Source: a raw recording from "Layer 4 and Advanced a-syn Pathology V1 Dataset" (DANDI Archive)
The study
Alpha-synuclein preformed fibrils, which seed Lewy-like aggregates, were injected into mouse primary visual cortex (V1). Neuronal calcium was then imaged in vivo to follow activity in layer 4 (3-6 months after injection) and, in another mouse line, at an advanced stage of pathology.

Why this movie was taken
It is one of many runs collected for that comparison, not chosen for its content, and may be uneventful. Live Scnn1a-Cre:GCaMP8s mouse 1155, 5 months after injection; the file does not say whether it got fibrils or was a control. Two-photon imaging of GCaMP8s, mainly in layer 4 excitatory neurons, which brightens when they fire; aggregates are not labelled. The run is labelled DG, read as drifting gratings; stimulus times are not stored. Left: fluorescence, fixed contrast. Right: same field, dF/F above each pixel's 30th percentile in this clip, 0% (black) to +105% (white); fine speckle is noise, embossed edges are tissue motion. The clip is an excerpt (raw frames 723-1322 of 1500, 10 Hz), 4 averaged per frame, so 0.4 s per frame, 0-59.6 s. Frames were rigidly aligned and smoothed; bleaching was not corrected. Scale not recorded; the picture may be rotated or mirrored.

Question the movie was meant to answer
Which labelled cells, if any, change in fluorescence during this visual stimulation run, when, and how are any changes distributed in time and across the field?

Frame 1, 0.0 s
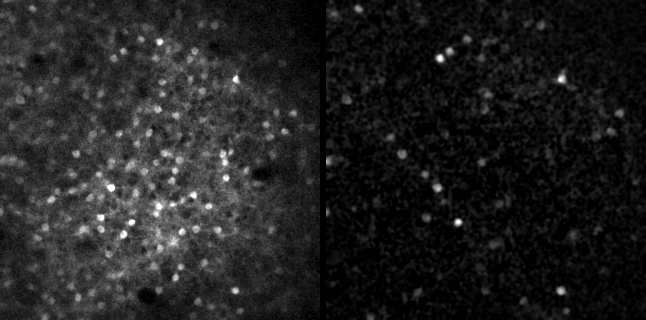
This is a patch of layer 4 in mouse visual cortex, where excitatory neurons, labelled through Scnn1a-Cre, receive visual input from the thalamus and pass it mainly to the upper layers. When these neurons fire, calcium enters through voltage-gated channels and GCaMP8s brightens. In healthy V1, each drifting grating typically drives only the cells tuned to its orientation and direction, with nearby cells often preferring different ones. The study asks whether alpha-synuclein seeding alters such activity; this mouse's treatment is unknown, so nothing here can be attributed to pathology.

At the start, the network is sparsely active. Well over a hundred cell bodies are visible amid diffuse glow from fine processes and out-of-focus cells, but only around twenty stand clearly above their own baseline, a few of them near the top of the dF/F range. They are scattered among silent neighbours, with three adjacent cells active together and a loose chain of others in the densely labelled region. Many neurons bright in raw fluorescence show no dF/F, so their brightness probably reflects indicator expression or resting calcium. The dark, cell-free gaps are probably blood vessels. Because calcium signals outlast spikes, some of these cells may have fired just before the clip began; whether a grating drove them cannot be told yet.

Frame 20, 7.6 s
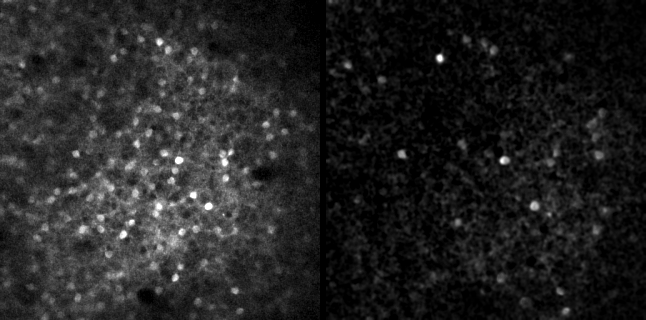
Many layer 4 neurons active at the start gradually quiet, and a different sparse group is active by 7.6 s. The whole field darkens from 0.8 to 2.0 s, which makes the first group seem to vanish. Relative to their surroundings, several of these cells lose calcium over two to three seconds, as expected when spiking slows and calcium is pumped out. One of the three adjacent cells stays raised throughout and flares again at 2.8-3.6 s, while its neighbours stay weaker, so adjacency does not dictate shared activity.

Isolated neurons light up meanwhile: one near the field's edge peaks around 3.6-4.0 s, and another, also active at the start, around 4.8 s. A cell with short processes brightens then too, either from calcium in its dendrites or a slight focal shift.

By 7.6 s, two neurons in the dense region rise strongly, with weaker cells around them, and the persistent one of the original three fires again. Diffuse glow surges at about 3 and 7.4 s, probably from active axons and dendrites, and dips across the field around 1.6 and 6.2 s, where motion or blood flow could contribute. A switch of grating could explain the turnover, as could spontaneous activity.

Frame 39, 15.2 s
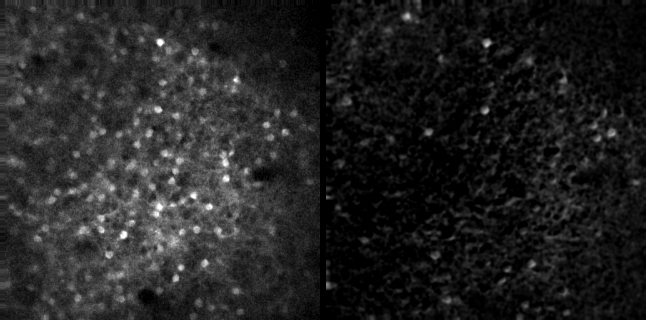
Activity passes to other layer 4 neurons in relay, with no single tight cell group taking over. The two neurons that had just flared in the dense region lose most of their dF/F by 8.8 s, leaving a faint tail to 10.0 s, as expected when spiking stops and calcium is extruded. The brightest cell outside that region fades more slowly, so it may have kept firing a little.

New responders are scattered: one at the field's border around 10 s, another near a corner that peaks strongly at 11.6 s, others from 12.0 s, and two more, far apart, by 14.0 s. A few cells near one margin brighten by 15.2 s. Durations differ too: one neuron stays modestly raised from about 10 to 15.2 s, while another peaks near 11 s, dims, then returns at 15.2 s. Differently tuned cells following successive gratings could produce this, but so could spontaneous firing.

Diffuse signal is low from 8.8 to 10.4 s, then returns and jumps at 12.0 s; by 15.2 s, embossed texture indicates tissue movement, so weak changes there are unreliable.

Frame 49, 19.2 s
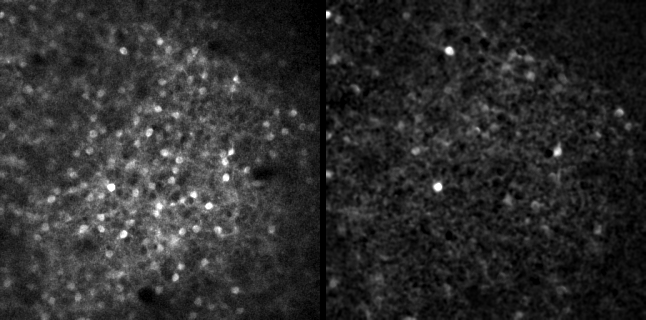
Activity in layer 4 moves from one small set of neurons to another within about two seconds. By 16.0 s, two separated neurons rise strongly: one already mildly active at 15.2 s, the other with a short process. Both remain raised through 18.0 s, then fade by 19.2 s, probably because spiking slows or stops and calcium is cleared.

As they decline, a neuron in the dense region flares at 18.0 s and stays bright, while a distant one starts weakly and is near the top of the range by 19.2 s. A third, beside a cell that stays dim, brightens from 18.4 s, though a dark edge there suggests displacement adds to its signal. These staggered onsets could reflect differently tuned cells responding to a new grating, or independent firing.

The field-wide dip at 16.8-17.6 s leaves the active cell bodies visible. It need not mean that firing stopped: quieter axons and dendrites, focus or blood flow could each lower the diffuse glow. The glow returns from 18.4 s just as the new cells fire, which favours neurites sharing their drive. The margin cells noted at 15.2 s are gone by 16.0 s, so movement may explain them.

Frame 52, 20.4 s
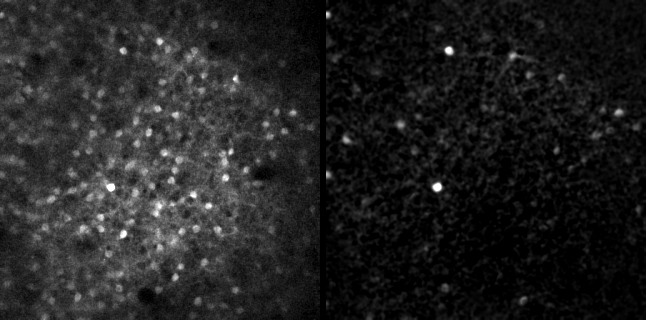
Two layer 4 neurons keep firing while most of the network goes quiet. The dense-region cell that flared at 18.0 s and the distant one both stay near the top of the dF/F range through 20.4 s, where clipping hides any further rise or small decline. GCaMP8s decays within about a second after a brief burst, so a plateau this long probably needs continued spiking. A preferred grating still on screen could sustain it, as could spontaneous bursting.

The third neuron fades steadily as its dark edge disappears, which supports displacement having contributed to its signal. Two other scattered cells brighten modestly by 20.0 s. At 20.4 s another cell shows thin branching processes, suggesting calcium in its dendrites, although a focal shift could also reveal them.

Diffuse signal falls across much of the field, from reduced activity in axons and dendrites or from a change in focus or blood flow.

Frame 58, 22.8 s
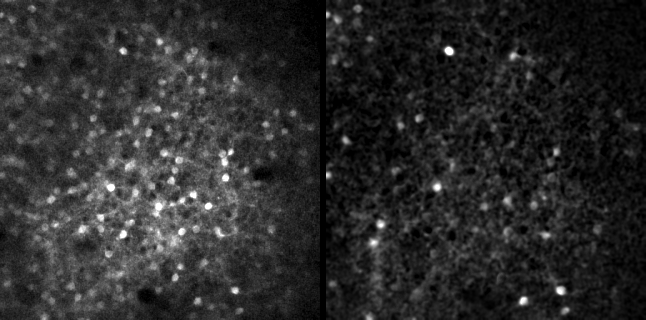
Layer 4 recruits a new, staggered set of neurons while two sustained cells keep firing. The dense-region neuron stays near the top of the range and has eased only slightly by 22.8 s; the distant one shows no decline. Both plateaus probably still need continuing spikes, and clipping hides smaller changes.

At 20.8-21.2 s diffuse signal dips across the field while both cells stay bright, about four seconds after the previous dip. A recurring pause in neurite activity, as between gratings, would fit that spacing, although focus or blood flow could contribute. As it recovers, a previously faint neuron near one edge jumps at 21.6 s and stays raised. Another nearby climbs from 22.0 s to strong by 22.8 s, and two close neighbours elsewhere brighten together from 22.4 s. A grating change could recruit them, as could spontaneous firing.

By 22.8 s dark spots beside some cells suggest movement or a focal shift, so weaker responders, and the branched cell's processes, are uncertain evidence of firing.

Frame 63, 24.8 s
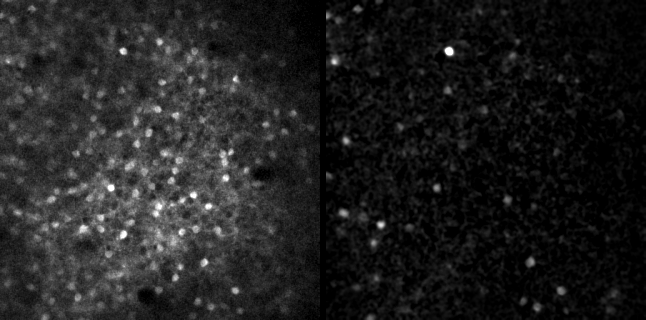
Layer 4 winds down over these two seconds: most of the newly recruited neurons stop or slow their firing, and only a few start. Diffuse signal peaks at 23.2 s and then falls to about a third of that rise by 24.8 s. One dense-region neuron flares at 23.2 s and decays smoothly, as expected after a short burst. The dense-region cell that was sustained earlier now fades clearly, to about half by 24.8 s, while the distant one holds, so the two probably do not share a single drive. The two close neighbours dim too, one more than the other, and of the pair near the edge, one is fading by 23.2 s while the other holds until 24.0 s. A grating ending could explain this collective decline, but a change in focus or blood flow would also lower the background and exaggerate the fading.

Against that falling background, three scattered neurons brighten by 24.4 s, so their rise is probably real firing. The distant neuron stays near the top of the range throughout, now for more than five seconds, which suggests continuing spikes that outlast its neighbours' drive.

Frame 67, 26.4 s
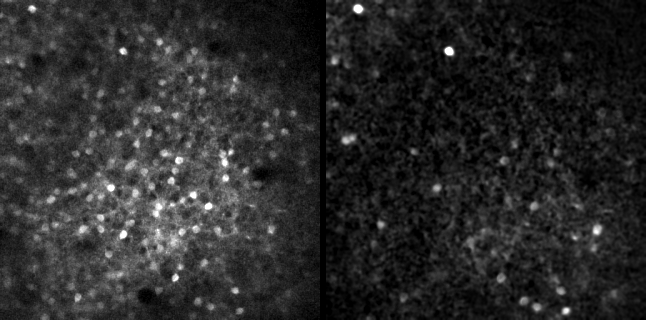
Layer 4 swings back from its lull as another scattered set of neurons starts firing one after another. The first, near a corner of the field, is faint at 24.8 s, strong at 25.2 s and near the top of the range from 25.6 s. One near the opposite corner builds from 25.6 s, and others appear at 26.0-26.4 s, the strongest beyond the dense region's edge. Two of these look ring-shaped at 26.0 s, as expected if GCaMP8s is mostly excluded from the nucleus, which favours calcium entry over noise.

A cell still active at 24.8 s fades by 25.6 s, so recruitment again overlaps with decay. The distant neuron stays near the top of the range, now for about seven seconds, unaffected by this turnover.

Diffuse signal returns from 25.6 s, with patchy, process-like texture in the dense region by 26.4 s, probably from active dendrites and axons, though a focal shift could contribute. A new grating might explain this spread of onsets, as might spontaneous firing.

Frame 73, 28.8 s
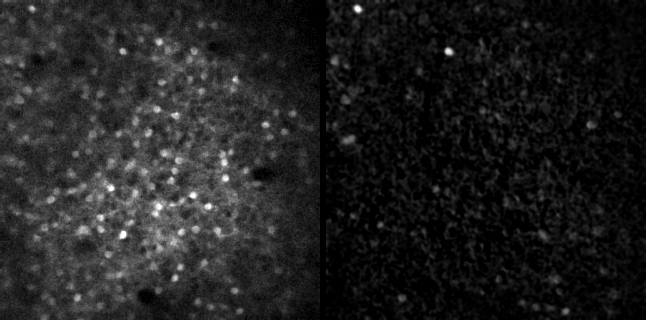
Layer 4 winds down again, as most of the neurons recruited since 25 s stop or slow their firing. Diffuse signal peaks at 26.8 s and is low by 28.8 s. The strong cell beyond the dense region's edge fades steadily to a trace, as does the one near the far corner, consistent with spiking ending and calcium being cleared over one to two seconds. Recruitment continues weakly: one neuron brightens around 26.8-27.2 s and then fades, and another near a margin rises modestly from 28.0 s. Several faint cells at 27.6-28.0 s coincide with embossed texture, so movement may explain them.

The distant neuron and the corner neuron stay high in dF/F, now for over nine and about three seconds, but both look dimmer in raw fluorescence by 28.8 s, suggesting their firing is finally slackening.

Diffuse lows near 17, 21, 25 and 28.8 s are roughly four seconds apart. A repeating grating cycle could produce this, but so could fluctuations in arousal, blood flow or focus.

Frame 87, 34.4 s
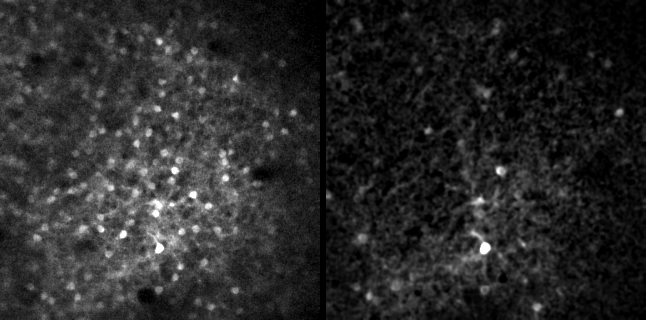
The longest-running activity ends, and layer 4 passes through another lull before a new burst. The corner neuron fades by 30.8 s and the distant one by 32.4 s, after more than ten seconds raised, consistent with spiking stopping and calcium being cleared. Meanwhile, a dense-region neuron flares at 29.2 s and fades over about four seconds, too slowly for one brief burst, so some firing probably continued. A cell near the field's margin builds from 30.8 s, peaks around 32.4 s and remains raised at 34.4 s.

Dark cell-sized spots at 32.4 s indicate movement or a focal shift. Diffuse signal wavers from 29 to 32 s, surges at 32.4 s, nearly vanishes at 33.6 s and is rising again by 34.4 s. The swings are less even here, but over the clip so far they still recur about every four seconds on average, as a repeating grating cycle would make them.

By 34.4 s a dense-region neuron reaches the top of the range together with a thick process, and two neighbours brighten, one with radiating processes. Strong firing with calcium in dendrites could explain this, but a shift in depth could have brought the cells into focus.

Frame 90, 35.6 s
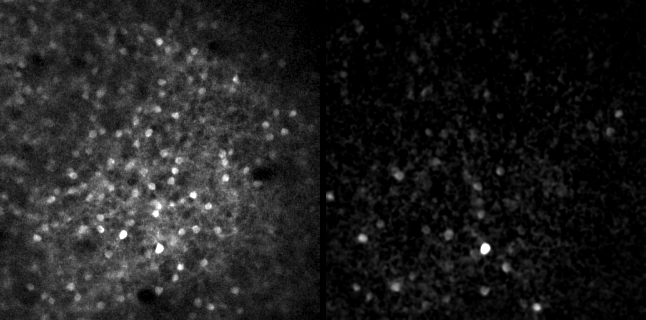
The dense-region neuron keeps its calcium high while the burst around it subsides. Its cell body stays at the top of the dF/F range through 35.6 s, but its thick process fades steadily to a trace. Dendrites have more membrane per unit volume and often clear calcium faster than the soma, so firing may be slackening. A small depth shift could also take the process out of view, and clipping hides any early decline in the soma.

The neighbour with radiating processes loses most of its signal, the cell beside it brightens briefly at 34.8 s before dimming, and another active dense-region neuron fades steadily. Meanwhile, one neuron toward the field's margin flares at 34.8 s and decays over the next second.

Diffuse signal falls sharply by 35.6 s, yet a few scattered neurons brighten modestly at 35.2-35.6 s. Their rise against a falling background favours real, staggered firing. Whether a grating drives them remains unknown.

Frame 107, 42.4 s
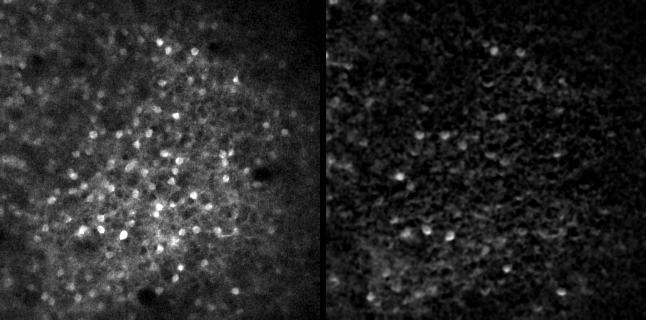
The dense-region neuron winds down while activity moves to a cluster elsewhere in layer 4. Its dF/F is still near the top of the range at 36.8 s, drops by 38.0-38.4 s, lingers around 60% through 40.0 s and is down to roughly 40% from 40.8 to 42.4 s. That tail is too slow for GCaMP8s decay alone, so it probably kept firing at a lower rate. A nearby neuron brightens from 36.0 s, peaks by 36.8 s and fades over about three seconds, more like a burst with a few later spikes.

From 37.6-38.0 s, several adjacent neurons near the field's margin brighten together; one approaches the top of the range at 39.2 s, then all fade by 41.2 s. Shared input could drive this local group, as could spontaneous co-firing.

By 42.4 s a few scattered neurons rise, including one already active intermittently since 35.6 s and one raised since 39.2 s. Crescent-shaped cells and embossed texture point to tissue movement, so the weaker ones are doubtful. Diffuse signal nearly vanishes at 36.8 and 41.2 s, and surges again by 42.4 s. These lows are about four seconds apart, which continues the earlier spacing and fits a repeating grating cycle.

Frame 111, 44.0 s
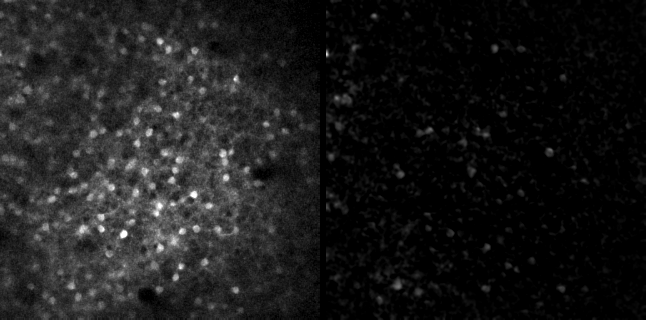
Layer 4 sinks into another lull, with only weak, brief recruitment. The scattered neurons that were raised at 42.4 s lose much of their dF/F by 42.8 s, and several keep only faint traces to 44.0 s. GCaMP8s can fall this fast after a short burst, but the embossing changes direction between 42.4 and 43.2 s, so tissue movement probably exaggerated both their brightness and its loss.

Against this decline, a neuron near the margin of the dense region brightens from 42.8 s, is strongest at 43.2 s and is dim by 44.0 s, consistent with a small burst. Another, on the far side of that region, emerges by 43.6 s and remains modestly raised at 44.0 s as the background falls, which favours real firing over a field-wide change.

Diffuse signal peaks at 42.8 s, about four seconds after the previous surge, and nearly vanishes at 44.0 s. This low comes a little early, less than three seconds after the last, but one short gap does not break the four-second spacing. Quieter axons and dendrites could explain the low, as could focus or blood flow.

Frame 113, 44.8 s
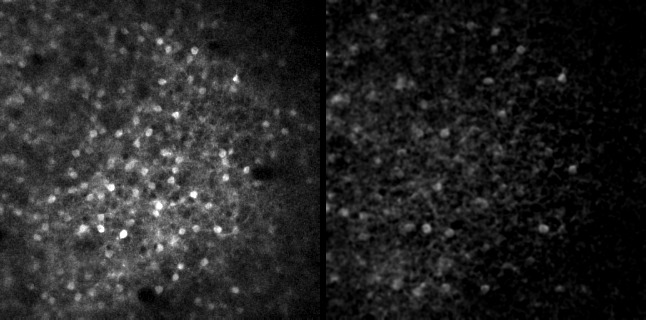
Layer 4 begins to leave its lull, with calcium rising more in the diffuse tissue between cells than in any strongly firing group. Diffuse signal increases slightly at 44.4 s and sharply by 44.8 s across most of the labelled tissue, but little along the sparsely labelled margin. Many weakly active axons and dendrites could produce this without much somatic firing, though recovery of focus or blood flow could also brighten the field.

A few scattered neurons stand above that rise at 44.8 s: one in the dense region, beside a cell already raised at 44.4 s, and two near the region's far edge. None approaches the top of the range, so these are probably small bursts at most. Another neuron still raised at 44.0 s fades as the background climbs, which suggests its firing has stopped. Some cell bodies also look sharper or fainter in raw fluorescence, so a small depth shift may contribute to both gains and losses.

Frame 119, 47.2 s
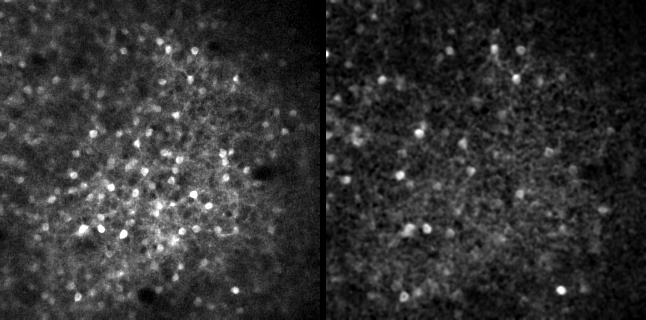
Layer 4 recovers in two steps: diffuse signal holds an intermediate level from 44.8 to 46.4 s, then climbs across the field to a stronger surge by 47.2 s, a little over four seconds after the last one. One neuron near a corner leads this recruitment, rising at 45.6 s and staying near the top of the range from 46.4 s, probably through repeated spiking. Its onset while the background is not rising favours real firing.

Others join later. A neuron at the dense region's edge builds from 46.4 s, another close by becomes strong by 47.2 s, and two adjacent cells jump together at 47.2 s, one of them firing again after its activity at 44.8-45.2 s. Two neurons toward another margin brighten from 46.8 s and show thin processes by 47.2 s, fitting dendritic calcium or a depth shift.

Crescent-shaped cells at 46.0 s indicate movement, so brief signals there are doubtful. The final diffuse rise reaches even the sparsely labelled margin, so focus or blood flow may add to neurite activity. A new grating could explain the clustered recruitment, as could spontaneous firing.

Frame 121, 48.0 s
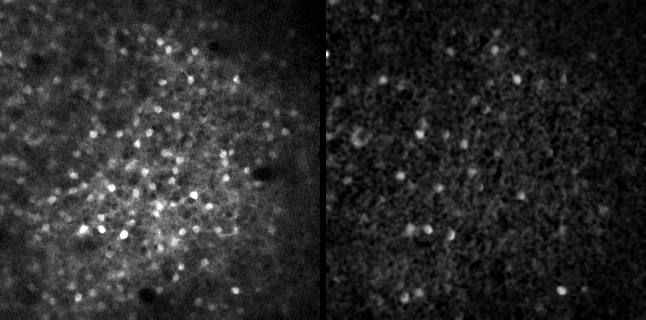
Layer 4 starts to wind down after a recruitment lasting only a second or two. Most neurons that rose by 47.2 s persist through 47.6 s, then dim together by 48.0 s. The corner neuron finally drops from the top of the range, as does the adjacent pair, though all three remain raised. Slower spiking and calcium clearance could explain this.

Toward the upper margin, thin processes are clearest at 47.6 s, then vanish by 48.0 s, while one of their two cell bodies stays fairly bright. Faster calcium clearance in dendrites would fit, as would a small depth shift.

Against the falling background, a neuron near the adjacent pair and another in the dense region brighten at 47.6 s and remain visible at 48.0 s, suggesting late, staggered firing. However, the first is crescent-shaped by then, like several others, so movement may inflate its signal. The field-wide diffuse drop likewise leaves quieter neurites, focus and blood flow all possible.

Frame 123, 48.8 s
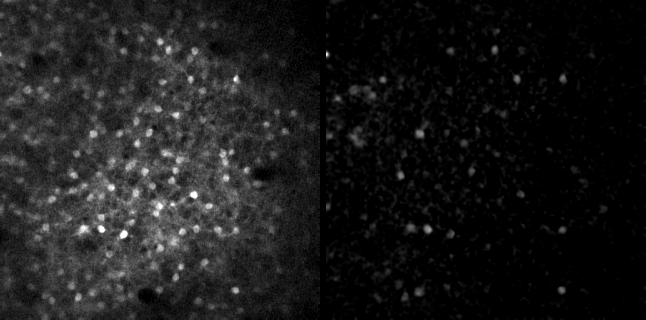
Layer 4 drops into another lull, but cells leave it at different rates. One dense-region neuron loses about a third of its dF/F by 48.4 s and is nearly gone by 48.8 s, as after a short burst. The corner neuron and one of three neighbouring active cells fade more gradually. The middle cell of that trio stays fairly bright, so its calcium is clearing more slowly or it is still spiking a little.

Against this decline, a neuron near the upper edge of the dense region, faint at 48.0 s, brightens by 48.4 s and holds to 48.8 s. Another, toward the far margin, emerges weakly. Both favour real, late firing.

Diffuse signal nearly vanishes on the sparsely labelled side first, while patches persist near the opposite margin. Locally active neurites could explain this, as could a tilt or depth shift. Because out-of-focus glow overlaps the cell bodies, its loss probably accounts for part of their shared dimming.

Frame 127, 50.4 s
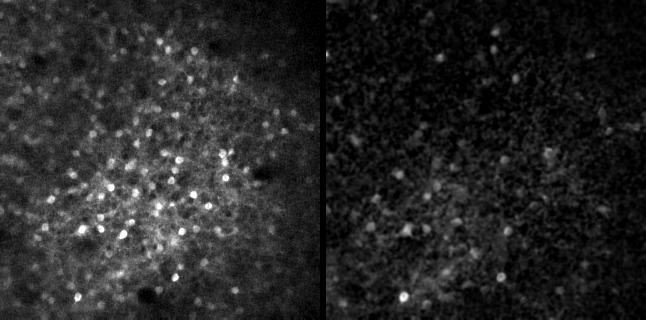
Layer 4 starts a new round of firing with a few scattered neurons, while the background is still low. A neuron at the dense region's lower margin is absent at 49.2 s, then jumps by 49.6 s, peaks around 50.0 s and dims slightly by 50.4 s. Its ring-shaped signal fits calcium-bound GCaMP8s in cytoplasm around an unlabelled nucleus. Another neuron farther along that margin instead climbs stepwise from 49.2 s to near the top of the range at 50.4 s, suggesting accumulating spikes. A third, inside the dense region, emerges at 49.6-50.0 s.

Earlier activity drains away meanwhile: the corner neuron is nearly gone, and the trio's middle cell fades while one neighbour holds and brightens at 50.4 s.

Diffuse signal jumps across the field only at 50.4 s, strongest in the dense region. Recruited neurites could cause this, as could focus or blood flow, so weaker cells appearing then, including one reappearing after 48.8 s, are less certain. A new grating remains possible.

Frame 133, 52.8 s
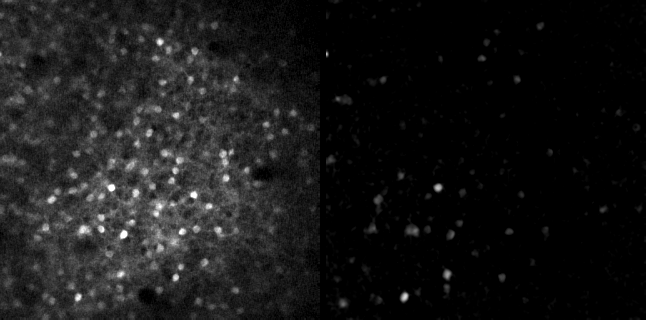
Layer 4 builds a staggered burst and then sinks into another lull, with three neurons outlasting the rest. One near the dense region's lower margin jumps at 50.8 s and stays near the top of the range to about 51.6 s before declining. A dense-region neuron, faint at 50.4 s, climbs steadily to a peak around 52.0-52.4 s, which suggests spikes accumulating over more than a second. The lower-margin cell that rose stepwise earlier stays near maximum to 52.4 s, probably through continued spiking.

Other responses are briefer: a neuron at the dense region's flank peaks at 51.2 s and then fades steadily, while a trio cell shows a thin process at 50.8 s and dims by 52.0 s, fitting dendritic calcium or a slight depth shift.

Diffuse signal, high through 51.6 s, nearly vanishes by 52.8 s. Quieter neurites, focus or blood flow could explain that, but the dense-region neuron's rise as the background falls favours real firing. A grating could drive this spread of timings, as could spontaneous activity.

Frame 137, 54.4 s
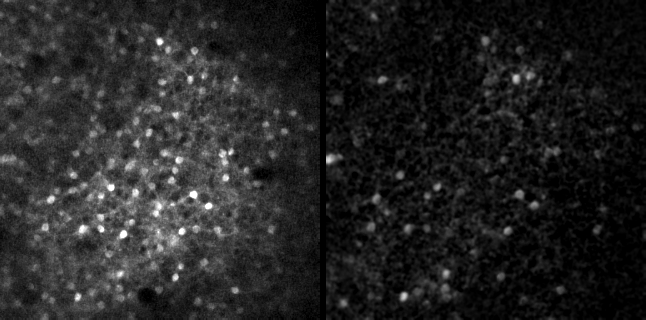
Layer 4 leaves its lull with another staggered recruitment, while the neurons that outlasted the last burst slowly quiet. The dense-region cell that peaked near 52 s dims by 53.2 s, regains a little by 54.0 s and falls again at 54.4 s, so a few late spikes probably slowed its decline. The lower-margin cell that rose stepwise barely fades further, which suggests it is still spiking.

One dense-region neuron is faint at 53.2 s, strengthens through 53.6-54.0 s and partly dims by 54.4 s, as its firing slackens. A cell at the field's edge appears by 53.6 s and keeps climbing, while one in the upper labelled tissue builds steadily and is joined by its neighbour at 54.4 s. Two other close neighbours jump together then, perhaps through shared input.

Diffuse signal rises from 53.6 s, with process-like texture near the upper pair. Active neurites could produce this, but a depth shift or blood flow could too. A new grating and spontaneous firing both remain possible.

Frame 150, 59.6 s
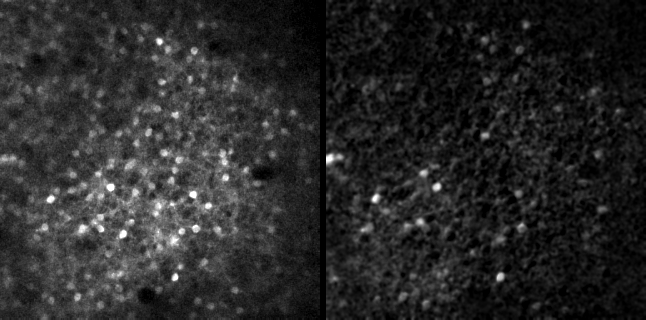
Layer 4 completes one more cycle of firing, lull and renewed recruitment as the clip ends. By 55.2 s a neuron at the dense region's margin and another inside it reach or approach the top of the dF/F range, while a third flares in the sparsely labelled tissue. Most then fade by 56.8 s as spiking slows and calcium is cleared, but the margin neuron stays raised, dims and brightens again by 58.8 s, which suggests renewed spiking. The edge cell follows a similar course, though its position at the border makes its signal less secure.

At 58.8 s, a lower-margin neuron and a dense-region cell jump against a low background, favouring real firing. Two close neighbours strengthen by 59.6 s, one of them active earlier at 54.4-55.2 s, but embossing across the field then indicates movement, so their rise and the diffuse recovery are less certain.

Across the clip, activity passes among sparse, overlapping sets of cells, while diffuse signal and new soma onsets keep returning about every four seconds. That regularity probably reflects the grating cycle driving much of the activity, but without stimulus times no single response can be assigned to a grating.

